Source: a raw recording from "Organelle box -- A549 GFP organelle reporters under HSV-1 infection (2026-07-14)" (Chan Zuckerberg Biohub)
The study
Live A549 human lung adenocarcinoma cells, each well carrying one GFP-tagged organelle marker, are left uninfected or infected with mCherry-tagged herpes simplex virus 1 at MOI 3 and imaged every 3 h on a spinning-disk confocal.

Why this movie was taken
It is one of 16 uninfected control fields for this marker (wells A1, B1), for comparison with 32 infected fields (C1, D1); nobody chose it for what it shows. Four panels of one field: top left, GFP-tagged NCLN (endoplasmic reticulum marker), the archive's maximum projection, which may not span the cells' whole depth; top right, label-free phase, one plane; bottom left, the virus's mCherry channel, one plane, with no virus added here; bottom right, Hoechst (DNA), one plane. 0.351 µm per pixel. Seven frames, at 0, 3, 6, 9, 12, 15 and 18 h after virus was added to the infected wells. Cells can move, divide or detach unseen between frames. Fluorescence is shown at gamma 0.7 with fixed contrast; the brightest parts can saturate. Bleaching, drift and focus are not corrected. Fields of one well may overlap.

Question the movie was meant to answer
Without virus, do the NCLN-GFP signal, cell shape, nuclei and cell number change over 18 h, and what does the mCherry channel show?

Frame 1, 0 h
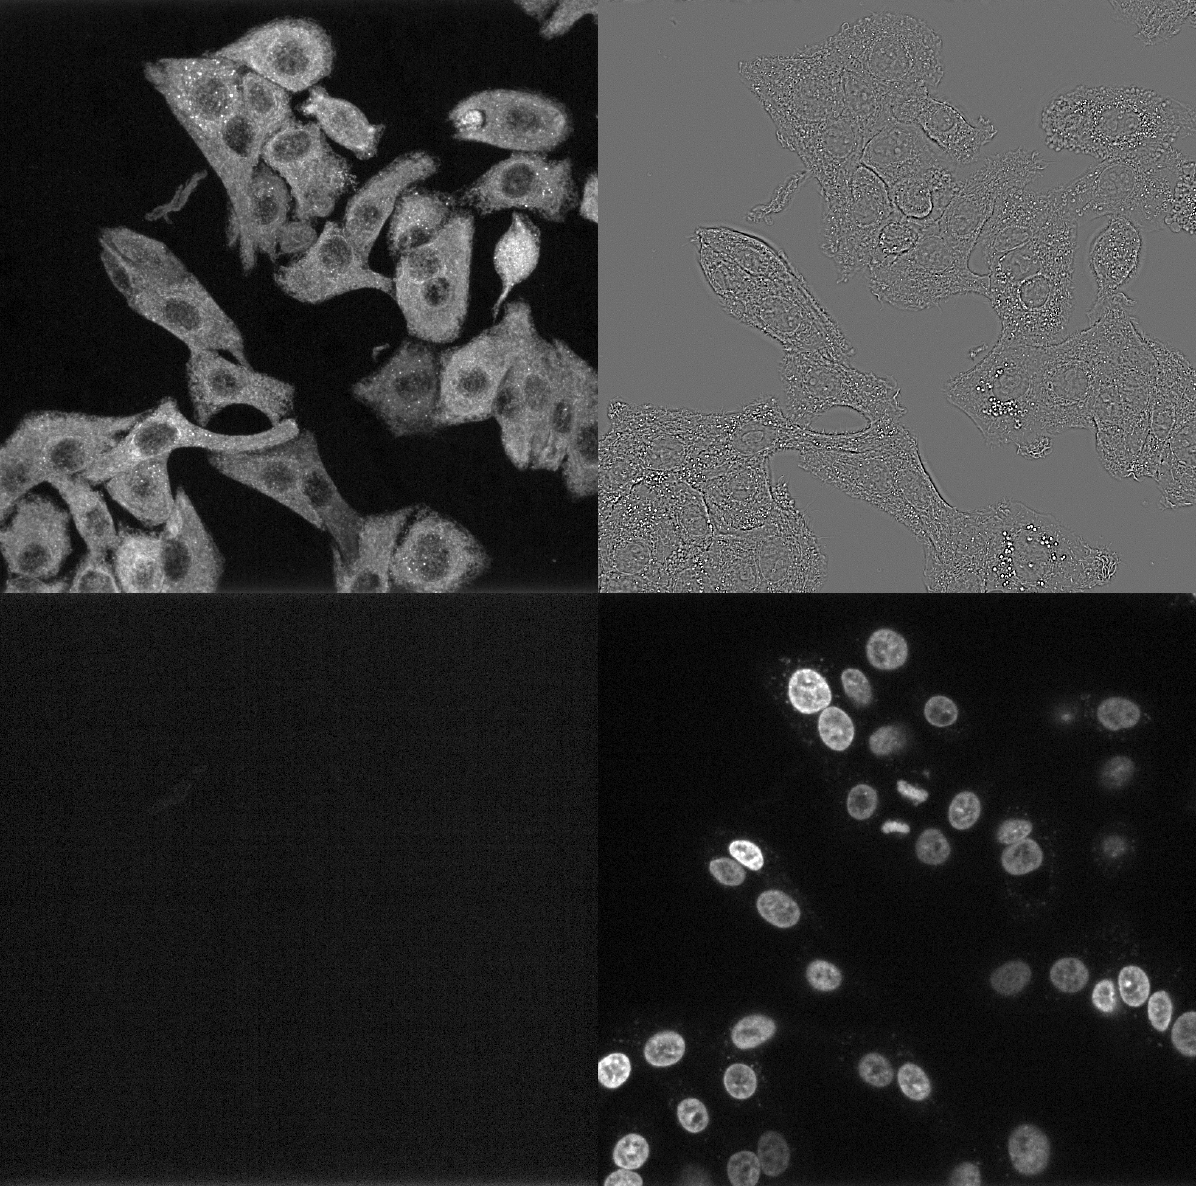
These A549 cells, an epithelial line from a lung adenocarcinoma, carry GFP on NCLN (nicalin), an ER membrane protein. In other work, nicalin partners with NOMO and TMEM147 at the translocon, where multipass membrane proteins are built (PMC7505659). Infected sister wells test whether HSV-1, which makes its glycoproteins in the ER and exits through the nuclear envelope, remodels this compartment. This uninfected field shows what growth and imaging alone do.

At 0 h the cells are spread and growing in loose islands with open substrate between them. NCLN fills the cytoplasm as a fine mesh and outlines many nuclei, as expected for an ER continuous with the outer nuclear membrane. Its level varies between neighbours, and some cells hold bright puncta of unknown identity. Most of the roughly 40 nuclei are smooth ovals in interphase. One cell in the upper island is dividing: two compact, parallel chromatin bars mark late anaphase or telophase, so the culture is cycling. One bright, tailed cell has a blurred nucleus and is probably rounded up above the focal plane. A spread cell at the upper right holds a small NCLN-bright body in a notch at its end, with faint, blurred DNA; it may be a dying cell or corpse. Two cells contain clustered refractile vesicles, perhaps lipid droplets or vacuoles.

The mCherry channel shows no cell signal; its one faint trace matches an elongated fragment also visible with GFP, probably autofluorescent debris.

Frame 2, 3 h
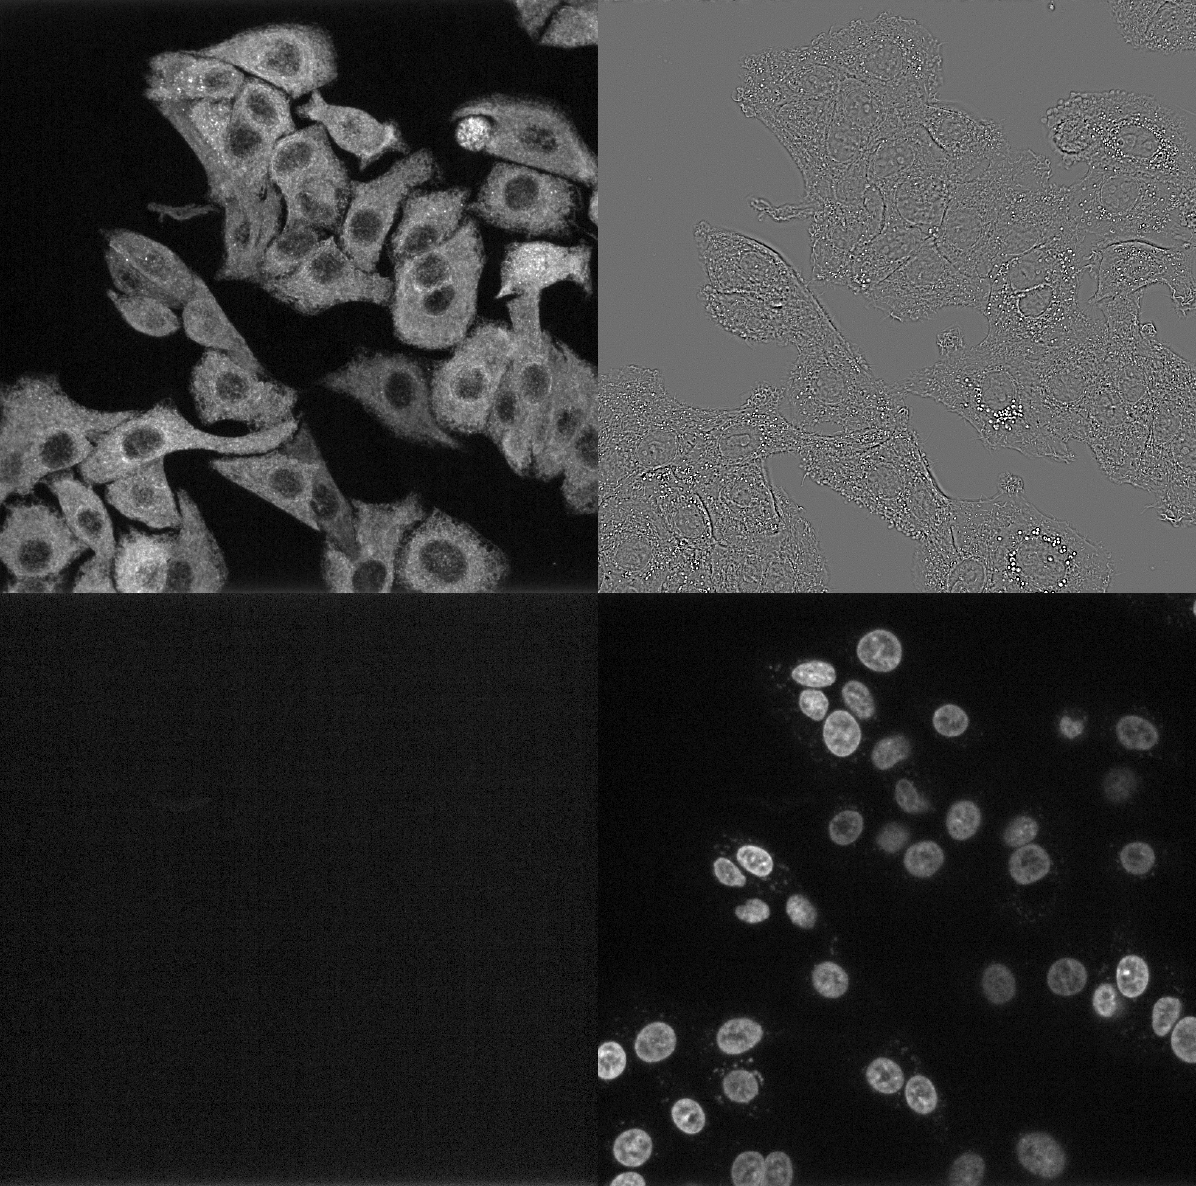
The uninfected culture keeps cycling. Two cells that were in interphase at 0 h, the puncta-rich cell in the upper island and a cell in the elongated central group, are each replaced by two smaller nuclei at 3 h, so both probably divided unseen. The central daughters have separated and look compact, as if still respreading. The telophase pair has rebuilt two small nuclei, and NCLN fills the cytoplasm around them, fitting ER and nuclear envelope shared between daughters.

The bright tailed cell has flattened beside its neighbours and its single nucleus is now in focus, supporting the earlier reading that it was rounded up. It stays bright, perhaps from high expression.

Next to a spread cell at the upper right, a bright body is now a sphere with small, clumped DNA, probably a dying cell or corpse, possibly being engulfed.

NCLN keeps its mesh, though bright puncta look fewer, which focus could explain. The mCherry channel still shows only the debris, which has turned.

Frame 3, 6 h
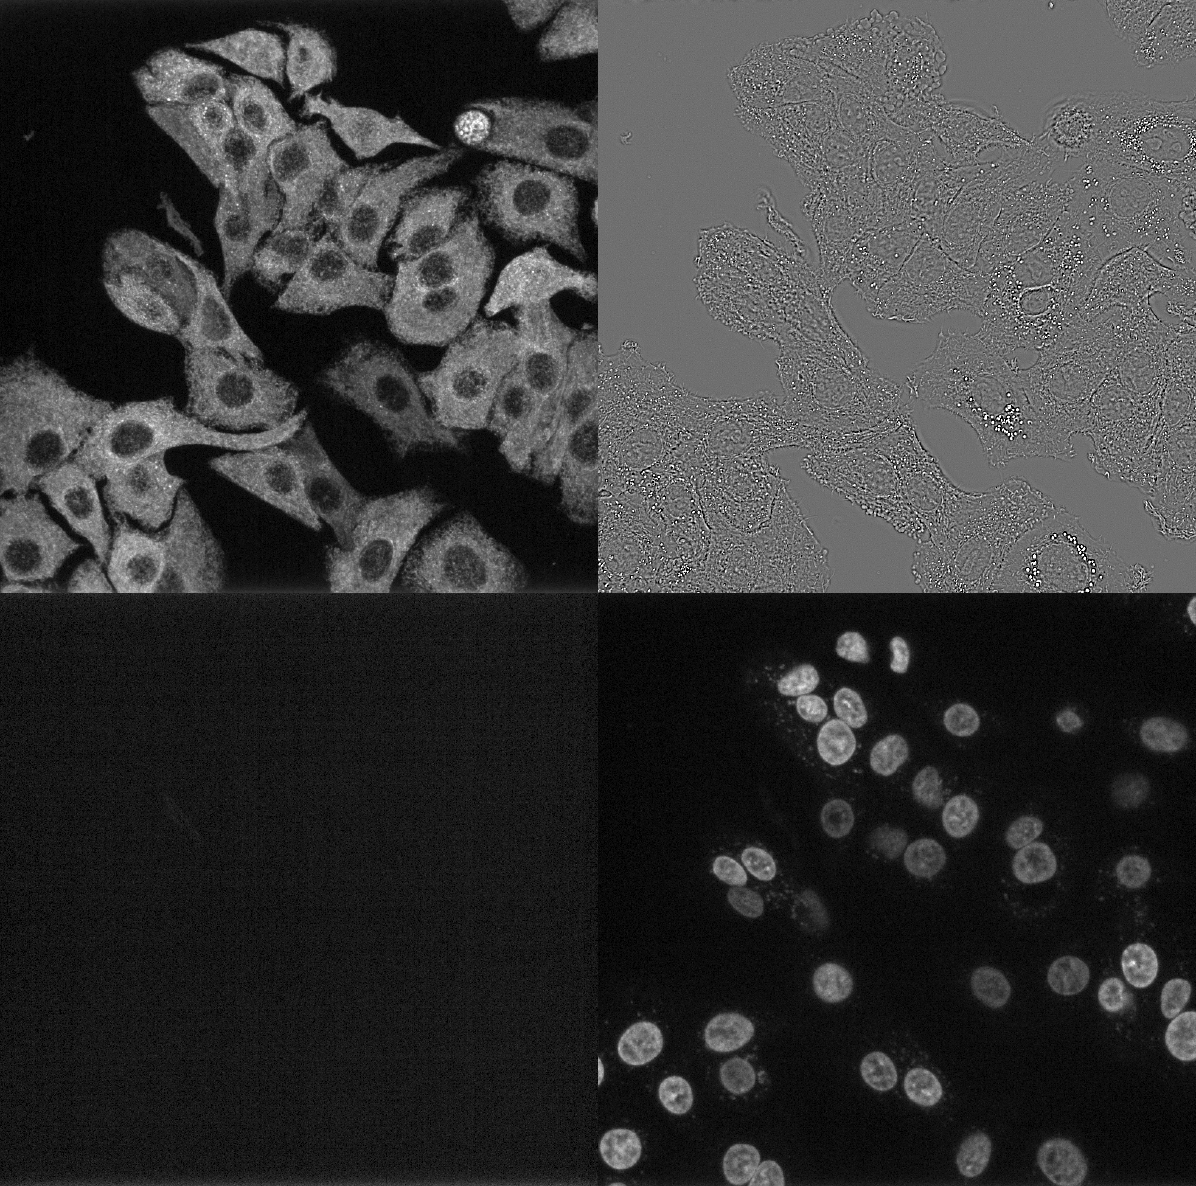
The uninfected culture is still proliferating. The large cell at the top of the upper island, in interphase with one big nucleus at 3 h, is replaced by two compact cells with smaller nuclei, one bean-shaped, so it probably divided unseen and its daughters are in early G1. The earlier central daughters are respreading: one has pressed against its neighbours and partly overlaps them, while the other has lengthened, its nucleus now dim in Hoechst, perhaps because it is out of focus.

The sphere beside the upper-right cell persists, with coarse NCLN-GFP clumps and a small DNA mass, about as large as at 3 h and somewhat dimmer. It still reads as a corpse, but nothing settles whether it is being engulfed.

One cell right of centre keeps a round NCLN-free space beside its nucleus. It lacks clear Hoechst signal, so a vacuole is likely, though a nucleus outside the DNA plane is possible.

Elsewhere the ER mesh and perinuclear outlines persist, and refractile vesicles still ring a few nuclei. mCherry again shows only the debris, so no cell fluoresces there.

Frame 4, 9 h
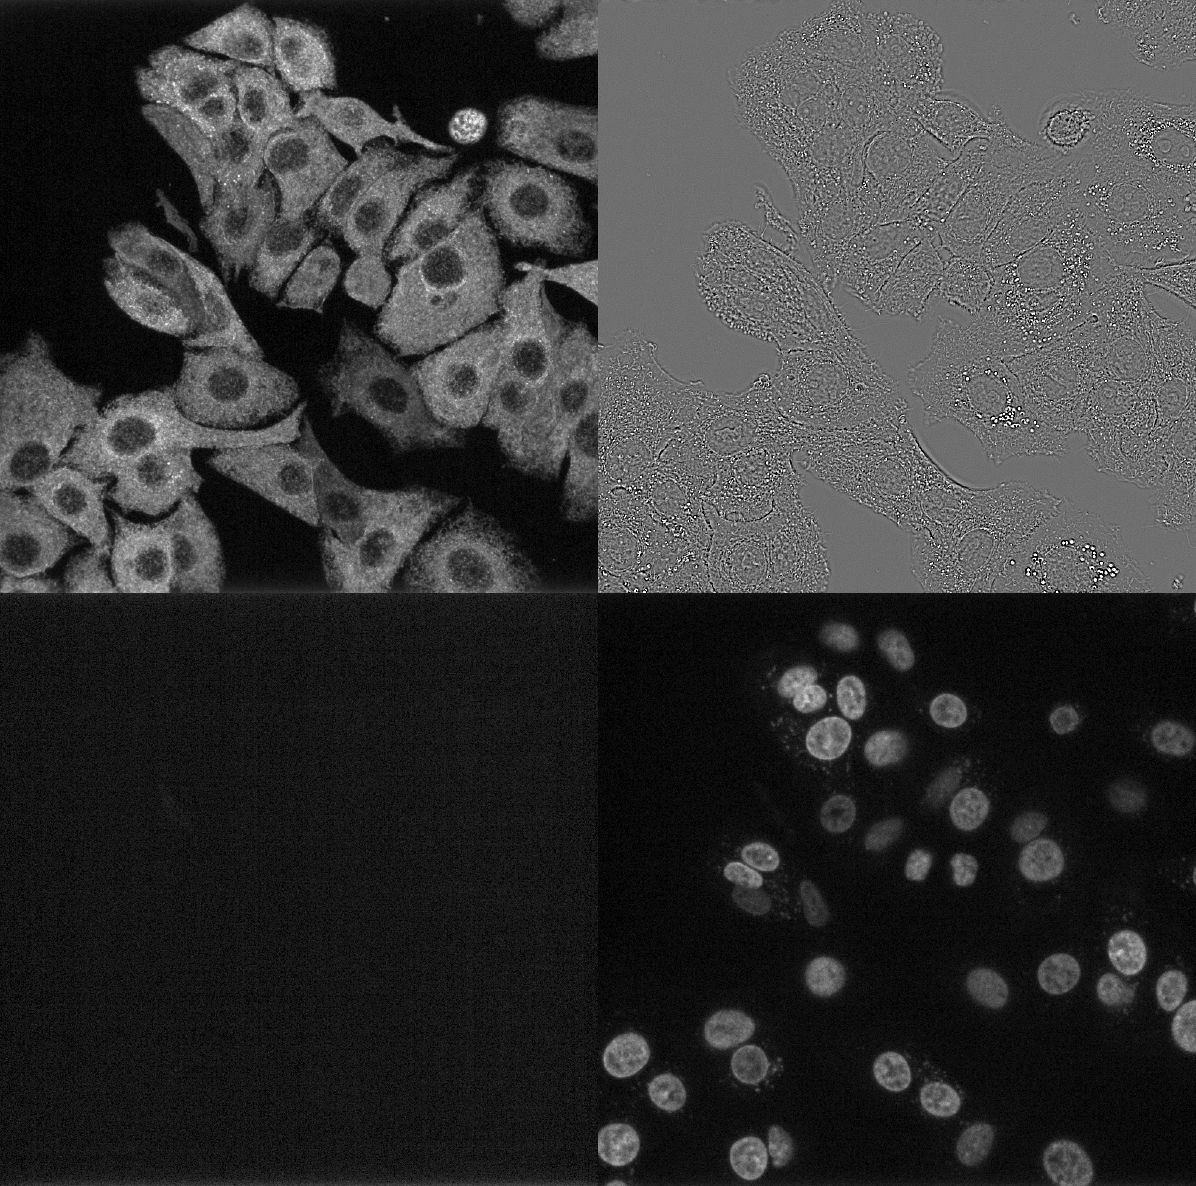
The uninfected culture keeps proliferating. The interphase cell at the lower edge of the upper island, with one large nucleus at 6 h, is replaced by two compact cells with small nuclei, one notched, so it probably divided unseen. NCLN fills both, but their nuclei scarcely show as dark holes, probably because ER above and below still covers them in these thick, unspread cells. The pair born before 6 h at the top has respread, and their nuclei are now larger ovals, as expected in G1.

The round NCLN-free space right of centre has shrunk to small pockets beside an intact nucleus, which favours a vacuole that emptied or broke up.

The corpse-like sphere now stands apart from the upper-right cell's NCLN signal. In phase, however, that cell's thin margin still appears to run past the sphere, so the ER rather than the whole cell edge seems to have drawn back, and engulfment stays open. The bright tailed cell is moving out at the right, so migration also alters the cell count here.

Elsewhere the ER mesh persists, and mCherry shows no cell signal.

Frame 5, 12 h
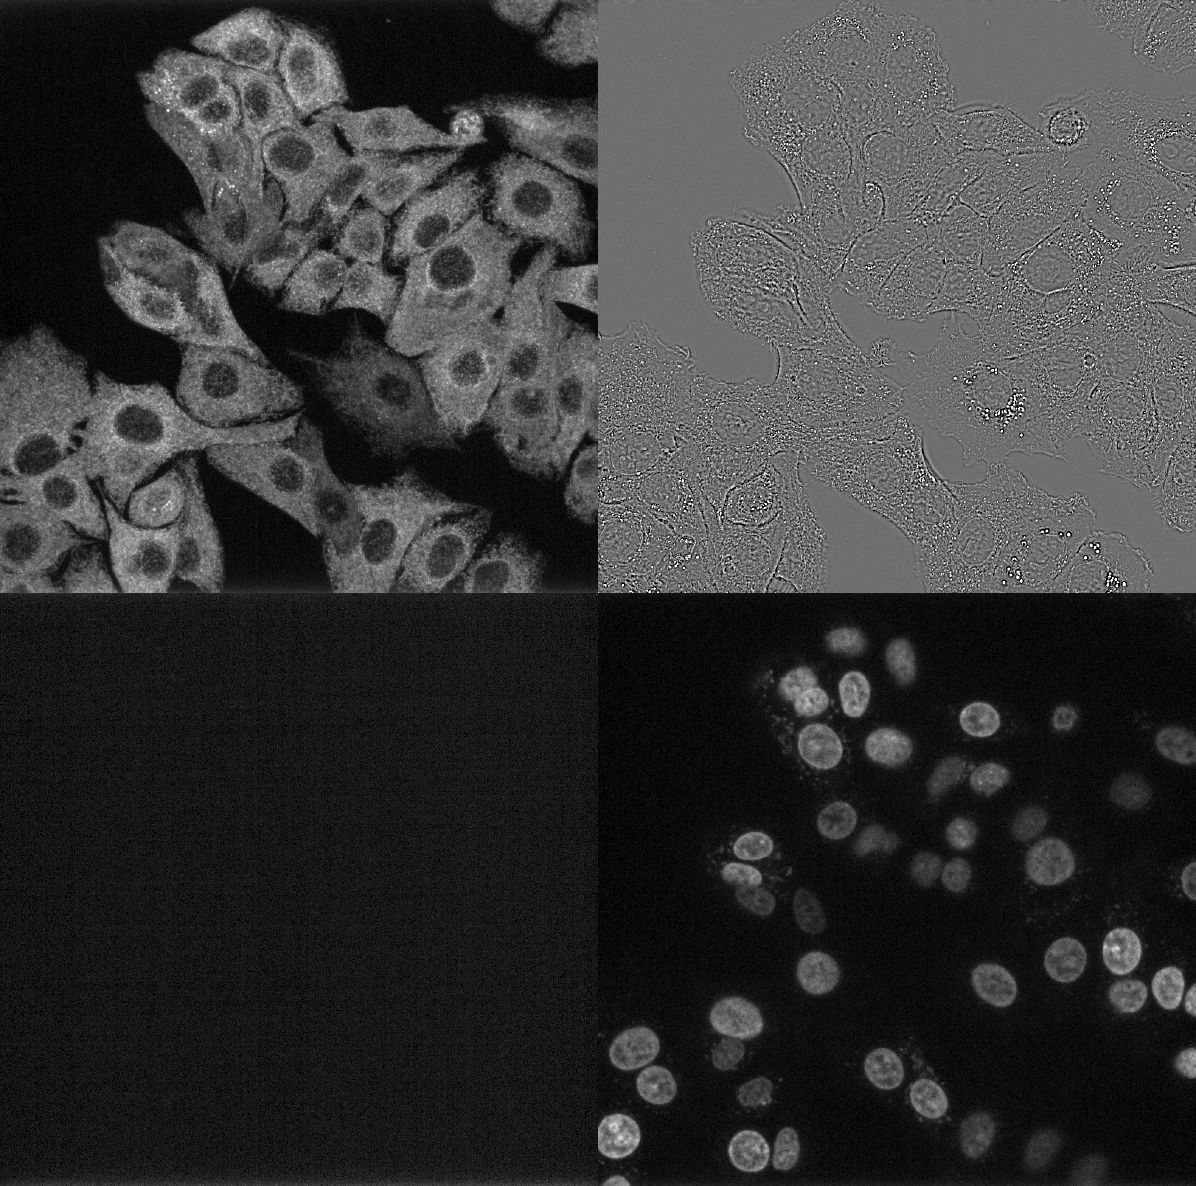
The uninfected culture is still multiplying, with at least three probable unseen divisions since 9 h. At the lower right, a large droplet-ringed cell is replaced by two smaller cells that each carry some of the refractile vesicles, so mitosis appears to have shared them out. In the lower-left group, a puncta-bearing cell gives way to two small nuclei. One daughter is compact and holds most of the bright puncta, suggesting uneven inheritance. The third pair lies below the upper island, its daughters already apart.

The pair born before 9 h has spread into contact, and their nuclei now show as NCLN-poor areas, supporting the idea that cell thickness hid them earlier.

The corpse-like sphere has dimmed by about a fifth in NCLN-GFP since 9 h, continuing a decline that began after 3 h, and a cell extending from the upper island now touches it. Degradation of the protein is possible, but clearance is not shown.

Elsewhere the ER mesh persists. The debris no longer shows apart from the cells and its mCherry trace has gone too, which ties that trace to the fragment rather than to living cells.

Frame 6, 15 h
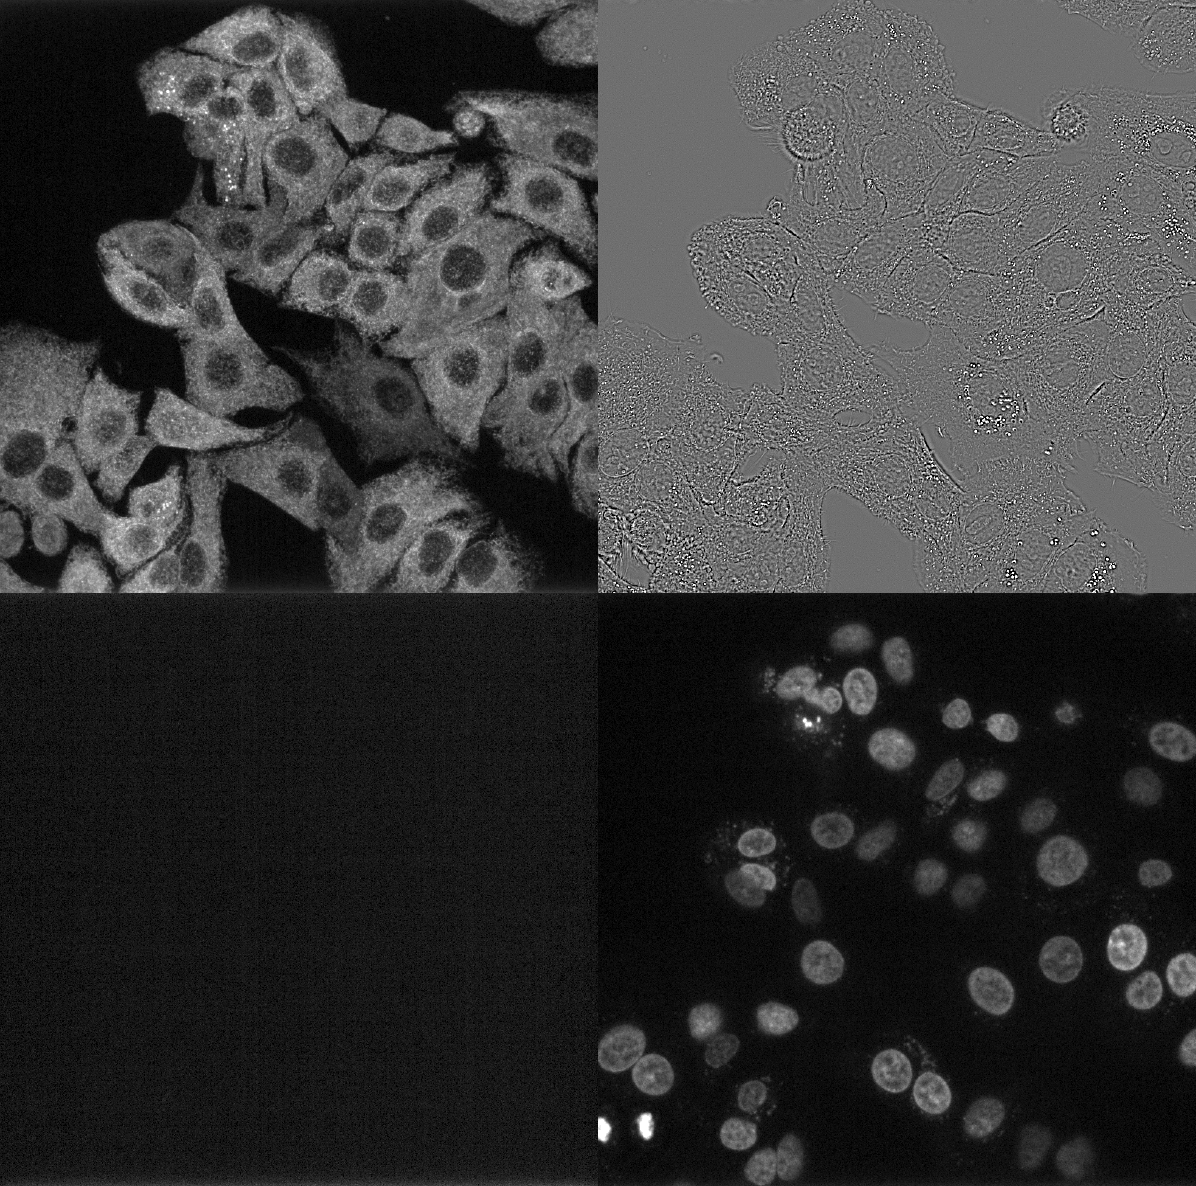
The uninfected culture now shows cells at several stages of division. At the lower-left corner, mitosis is caught directly: two very bright, separated chromatin masses lie near two rounded NCLN-filled cell bodies, fitting telophase. Two interphase cells with single nuclei at 12 h are each replaced by a smaller-nucleated pair, so both probably divided unseen: one in the lower-left group, whose daughters have pulled apart, and the one reaching the corpse from the upper island.

In the upper island, an oval interphase nucleus has given way to small, intensely Hoechst-bright clumps under a rounded, granular cell, with fine retraction fibres where it had spread. Its dim NCLN-GFP sheet has withdrawn from the island's edge. Cells make such fibres as they round for mitosis (PMC9106588), so a mitotic cell with much of its chromatin outside the DNA plane is the likelier reading; apoptosis, which also rounds cells and fragments DNA, is not excluded.

The older corpse persists, so touching it has not meant clearance. The puncta-rich daughter at the lower left has spread and kept its puncta, supporting uneven inheritance. A cell at the right edge, probably the bright tailed one that left by 9 h, has moved back into view.

Cells keep their ER mesh, and mCherry stays blank.

